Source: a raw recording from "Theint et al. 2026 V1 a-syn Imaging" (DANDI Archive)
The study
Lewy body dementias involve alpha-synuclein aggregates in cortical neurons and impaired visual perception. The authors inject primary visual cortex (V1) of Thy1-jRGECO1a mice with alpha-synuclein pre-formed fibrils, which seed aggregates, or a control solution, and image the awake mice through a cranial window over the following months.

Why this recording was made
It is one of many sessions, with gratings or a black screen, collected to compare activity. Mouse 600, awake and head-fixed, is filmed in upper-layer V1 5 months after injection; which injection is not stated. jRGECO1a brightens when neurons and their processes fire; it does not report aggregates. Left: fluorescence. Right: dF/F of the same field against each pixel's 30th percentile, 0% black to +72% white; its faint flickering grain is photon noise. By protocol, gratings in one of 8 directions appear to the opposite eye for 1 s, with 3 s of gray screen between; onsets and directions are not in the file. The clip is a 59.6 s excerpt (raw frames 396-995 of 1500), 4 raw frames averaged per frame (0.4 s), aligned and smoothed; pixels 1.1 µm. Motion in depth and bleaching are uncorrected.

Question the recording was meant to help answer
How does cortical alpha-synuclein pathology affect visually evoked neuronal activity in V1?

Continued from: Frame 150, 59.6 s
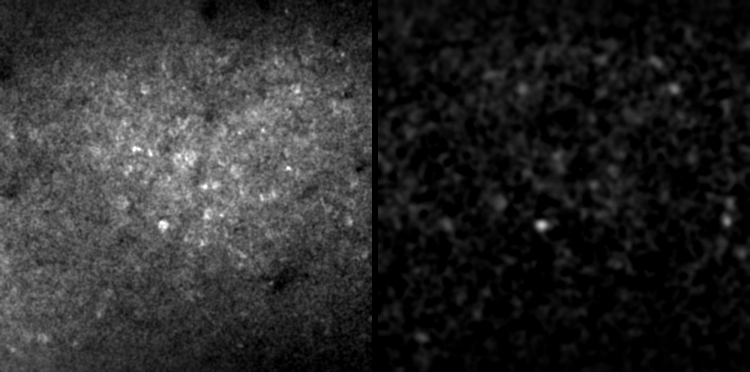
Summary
Pyramidal neurons in upper-layer V1 receive visual, local and arousal-related input. When they spike, calcium enters and jRGECO1a brightens, then dims as calcium is cleared. Here, small subsets take turns against mostly quiet tissue: two central somata lead at 0.0 s, and different cells dominate at 20.0 and 26.8 s. Some neurons recur with changing partners. The right-of-centre cell is strongly active around 5.6-8.0, 12.4, 20.0, 32.0 and 35.2 s, then stays raised from about 54.0 to 58.4 s. Broader recruitment with raised neuropil appears at 4.4-5.6, 20.0, 24.4, 39.2-39.6 and 51.6-52.0 s, but it soon narrows to a few cells.

Neuropil and most somata repeatedly fall together (3.6, 9.6, 13.2, 17.2-18.0, 21.2-22.0, 25.2-26.0, 41.2-42.8 and 52.8-53.6 s, more weakly at other times). The neuropil drops by 10-16% while unresponsive puncta keep their contrast and the resting cells their pattern, so real network lulls are likelier than light loss or motion in depth. Clear motion appears only briefly, near 6.4, 31.2 and 32.8-33.2 s.

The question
This movie does not answer how alpha-synuclein pathology affects visually evoked activity. It shows that individual V1 neurons still produce strong calcium transients 5 months after injection (20.0, 39.6 and 59.6 s), but that would be compatible with either treatment. The injection is unknown and aggregates are invisible. In other work, fibril-seeded somatosensory cortex showed raised spontaneous activity and synchrony (PMC8643497), but one clip cannot test that here.

It does support stimulus-locked activity. Field fluorescence varies most strongly at exactly 4.0 s, high within 0.8 s of multiples of 4 s and low 1.2-2.0 s after them. Average single-cell modulation also peaks at 4 s here and in three other grating recordings, including this mouse at 1 month, while two black-screen recordings, one from this mouse at 5 months, show no clear excess. Neuropil responses to gratings are known to be reliable and spatially coherent (PMC5519560). Stimulus-evoked arousal could contribute. Stimulus times, directions and group identity across many mice are needed to measure tuning or a treatment effect.

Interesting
1. The left-of-centre neuron begins nearly all of its bouts within 0.8 s of a multiple of 4 s (such as 4.4, 8.0, 12.4, 16.4, 24.0, 28.4, 36.0, 44.4 and 56.0 s), and the lower-left corner cell joins it at 4.8, 24.4, 36.4 and 56.8 s. They may prefer the same gratings. Confidence in the timing is good, in the tuning low. Stimulus logs would settle it.

2. The lulls follow activation by about 1-2 s, but similar ones occur in the black-screen recording of this mouse, so gratings may time a pause the network also makes spontaneously. Inhibition or falling arousal could cause it. Membrane-potential recording with pupil and running measurements would test this.

3. Right-of-centre and right-edge neurons are co-active more than their shared 4 s timing explains (correlation 0.62, against at most 0.25 when one trace is shifted by whole cycles), strongest near 12.4, 32.0 and 35.2 s. Shared input or coupling is likely; which one is unknown. The right-of-centre cell's bout of over 4 s (54.0-58.4 s) also suggests internal drive. Longer recordings in darkness and with gratings would test it.

4. Several compact spots, including a cluster left of centre, stay bright from 0.0 to 59.6 s with little dF/F. They are probably sensor accumulated in lysosomes, seen with jRGECO1a in V1 and in Thy1 lines (PMC4846379, PMC6181368), or autofluorescent lipofuscin. LAMP1 staining could test this, with phospho-synuclein staining for any link to pathology.

